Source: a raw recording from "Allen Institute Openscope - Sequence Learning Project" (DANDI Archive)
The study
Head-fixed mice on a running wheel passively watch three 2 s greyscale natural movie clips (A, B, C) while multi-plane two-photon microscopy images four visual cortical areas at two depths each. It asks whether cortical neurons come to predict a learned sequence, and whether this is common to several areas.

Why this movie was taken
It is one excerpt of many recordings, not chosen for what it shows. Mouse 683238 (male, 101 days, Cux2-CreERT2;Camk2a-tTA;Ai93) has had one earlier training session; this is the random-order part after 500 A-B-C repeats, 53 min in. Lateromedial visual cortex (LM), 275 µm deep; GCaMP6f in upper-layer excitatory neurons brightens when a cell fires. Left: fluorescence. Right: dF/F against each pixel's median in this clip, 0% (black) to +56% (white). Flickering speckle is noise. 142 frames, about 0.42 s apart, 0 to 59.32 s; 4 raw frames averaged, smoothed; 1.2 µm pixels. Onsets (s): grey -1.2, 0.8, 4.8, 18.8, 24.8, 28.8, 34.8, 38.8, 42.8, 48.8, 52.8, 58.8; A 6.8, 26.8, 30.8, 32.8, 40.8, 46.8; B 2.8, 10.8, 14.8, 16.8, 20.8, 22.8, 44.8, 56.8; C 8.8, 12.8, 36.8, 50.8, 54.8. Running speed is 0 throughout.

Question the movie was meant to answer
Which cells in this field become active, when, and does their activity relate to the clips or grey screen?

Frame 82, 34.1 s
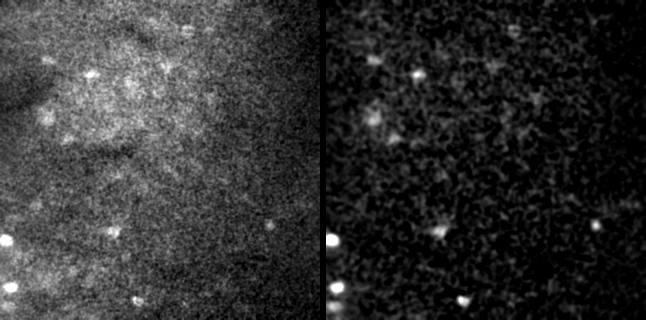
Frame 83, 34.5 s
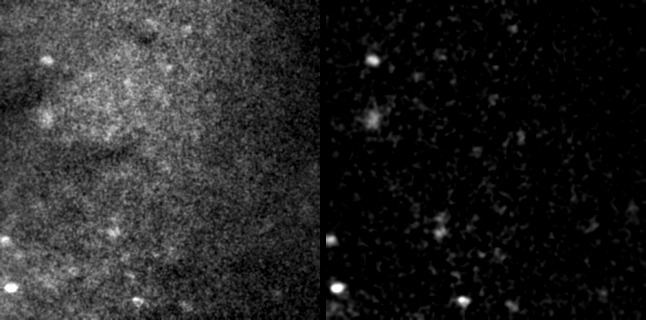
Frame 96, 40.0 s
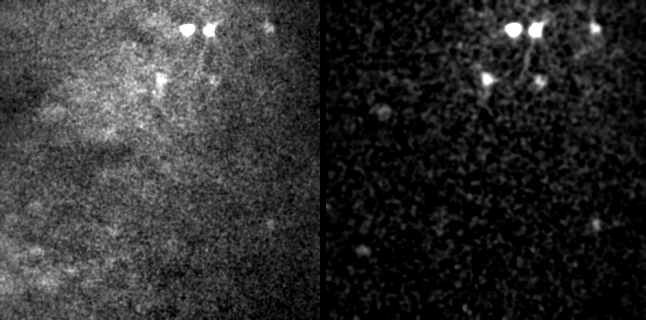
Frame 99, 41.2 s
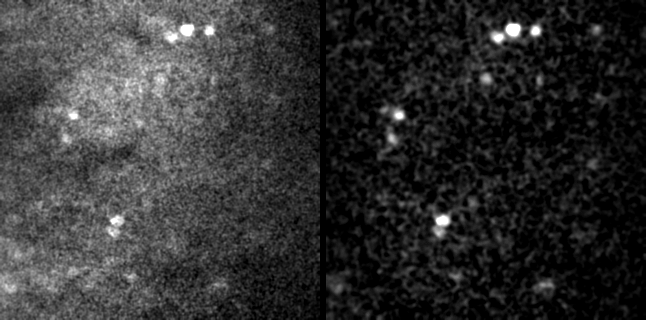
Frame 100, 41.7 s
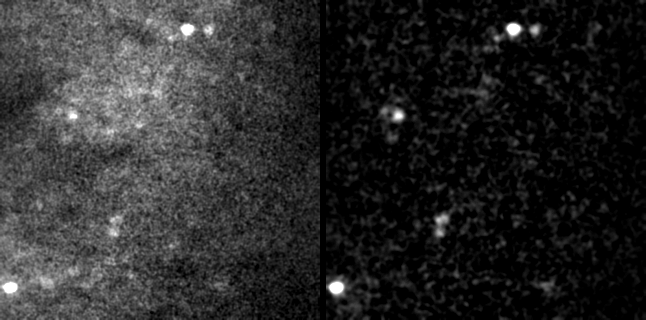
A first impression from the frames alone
One scattered group of cells recurs in grey, C, and the B-to-A switch. Seen: at 35.3 s (grey) the cell above the dark gap, the upper cell, a central cell, the lower-central cell and the lower cell are active together. At 38.7 s (end of C) four are active again at the same positions, two of them faintly: upper, central, lower-central and lower. At 37.0 s (start of C) upper, central and lower are active. At 46.7 and 47.1 s (end of B, start of A) the above-gap, lower-central and lower cells return together. The notes treat these cells one by one and record only some of the repeats. Established: upper-layer pyramidal cells are recurrently connected, and reactivated ensembles are known in other cortical work. Inference: a distributed ensemble may be recalled under different stimuli, which would also explain why the lower cell looks late-B-preferring yet fires in C and grey. Chance overlap among frequently active cells during a busy epoch is the main alternative.

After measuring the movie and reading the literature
Four visual cells active together on two days
In a resting mouse, four of five scattered visual-cortex cells seen active together in a one-minute clip were also active together in a clip from the day before but not in one from the day after, and why they go together is untested.

What could not be shown comes first. Whether arousal or wiring ties these cells together is untested: running is zero, and there is no pupil record and no whole-session trace. Two claims of my first draft failed when tested. The rise of other cells after 33 s is not significant in this clip (p=0.10), and the lower cell answers the late part of B in 3 of 6 early trials, so it is not gated all-or-none.

The activity the first reader saw is real. Five of five cells are active at 35.3 s, three at 37.0 s, four at 38.7 s, and three at 46.7 and 47.1 s, with no motion or brightness artefact. It is not one group recurring four times. The first three sightings lie in one bout from 34.1 s, and central fires only in it. Three of five return eight seconds later.

The same mouse's other sessions register onto this field. The day before, four of five cells are co-active again, with mean r 0.49. Among 65 four-cell sets co-active in some frame of the main clip, this set has the highest day-before correlation, though the sets overlap. Its six pairs average 0.49, against 0.09 for 36 other co-active pairs. On both days r exceeds a +-2.1 s jitter null (0.44 and 0.49 against 0.33, p about 0.008). The day after, in fixed-order clips with poorer registration, r is about 0.05 and central fires without the others. So the group repeats in 1 of 2 sessions.

Evidence against a special group is considerable. Three of five are the field's most active cells. Eight of 23 cells are mostly late-active on both days, no more than chance (p=0.13). Within the late half, four-at-once frames are not beyond circular shifts (p=0.18 and 0.065), and other late-active sets reach equal correlation in 4-14% of cases. Gap and upper are uncorrelated inside the busy window.

Clip tuning adds a part: the lower cell fires late in B on both days (5 of 8 and 3 of 5 trials), so the 46.7 s return is partly the end of B. It does not explain the firing in grey and C.

I favour shared slow epochs of activity including four often-active cells (45%), over a persistent sub-network (30%) and chance overlap (22%). Frames of 0.42 s and slow GCaMP decay blur simultaneity, and a one-minute excerpt may simply catch one busy half.

The record reports none of this. PMC8376248 already shows co-active groups lasting across days; what is left is one small further example in LM.

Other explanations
- A persistent sub-network (about 30%). For: of 65 four-cell sets co-active in some frame here, this one has the highest r the day before (0.49; the sets overlap and share cells). The 6 pairs within it average 0.49, against 0.09 for 36 co-active pairs outside it and 0.07 for 174 pairs never co-active. Lower-central with lower stays at 0.65-0.66 on both days without late-B windows. Against: central does not join the day before (1 active frame) and fires alone the day after. Four-cell r the day after is 0.04-0.06. Within the late-active pool the group is only in the top 4-14% of sets. Co-active pairs in general do not persist (0.09 against 0.07). Wiring untested.
- Chance overlap of the most active cells in a busy epoch (about 22%). For: three of five are the field's most active; four-at-once frames in the late half are not beyond circular shifts (p=0.18 here, 0.065 the day before); only two good days. Against: the jitter tests and the first rank of 65.
- Clip phase alone (about 2%). Four-cell r is still 0.46 and 0.56 without late-B windows, and cells fire in grey and C.
- Motion, focus or neuropil (about 1%). Excluded as; r unchanged by annulus and radius.
- "Grey-A-A-grey" as trigger. This run is near the onset in both clips; one clean case each, and A-A runs at 0.8 and 50.8 s the day before do not recruit the group. Not testable further.

Excerpting and averaging: 4 raw frames (0.42 s) per image plus GCaMP6f decay merge nearby events, so they could make separate firing look simultaneous and one bout look like repeats; order within a bout is unresolved. A one-minute excerpt could by chance catch one busy half, and the split at 33 s was chosen after looking. Smoothing and projection do not create spots over 40 px apart; this is a single plane, not a projection.

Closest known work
- PMC8376248 (opened, passages read; eLife 2021, Long-term stability of cortical ensembles): the nearest. Same: layer 2/3 visual cortex of awake mice, co-active groups in spontaneous and evoked activity, some stable across days and losing part of their members. Differs: gratings and blank screen, statistical detection, up to 46 days. Left as new: only one further example, four cells over two days, in LM with film clips.
- PMC8397750 (opened, passages read; Nat Commun 2021). Same: mouse V1 cells answer fixed episodes of a natural movie with variable gain. Differs: V1, weeks. The lower cell's late-B response with variable size fits this.
- PMC9481246 (not opened, abstract opening; eLife 2022). Behavioural state modulates visual responses.
- PMC11015011 (not opened, abstract opening; Nat Commun 2024). Visual-cortex ensembles with activated and inactivated members.

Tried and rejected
- One five-cell ensemble: rejected; central has a single bout and joins the group in 0 of 2 other sessions.
- 35.3, 37.0 and 38.7 s as separate recalls: rejected.
- An all-or-none state gate on the lower cell's late-B response, claimed in my first draft: withdrawn, 3 of 6 early B trials pass z>4 here.
- A field-wide switch on both days, also in my first draft: withdrawn for this clip (p=0.10); holds the day before (p=0.002).
- Shared late activity as evidence of a special group: not supported, 8 of 23 cells, p=0.13.
- Stable co-activity across the field: weak. Cross-day similarity of pair correlations 0.26 over 23 cells, 0.13 (p=0.048) without the five.
- Late-B tuning of lower-central: p=0.015 the day before, 0.22 here. Lower late-B the day after: p=0.14.
- Recurrence in the other mice: 16 frame pairs v jitter 12 (p=0.34) and 50 v 51 (p=0.54); fixed-order clip of this mouse 129 v 102 (p=0.08).
- Drift, focus, brightness or repeated frames: rejected.
- Random four of both-day cells (p=0.002) is not a fair test, since it ignores how the cells were chosen; replaced by the 65-set comparison.

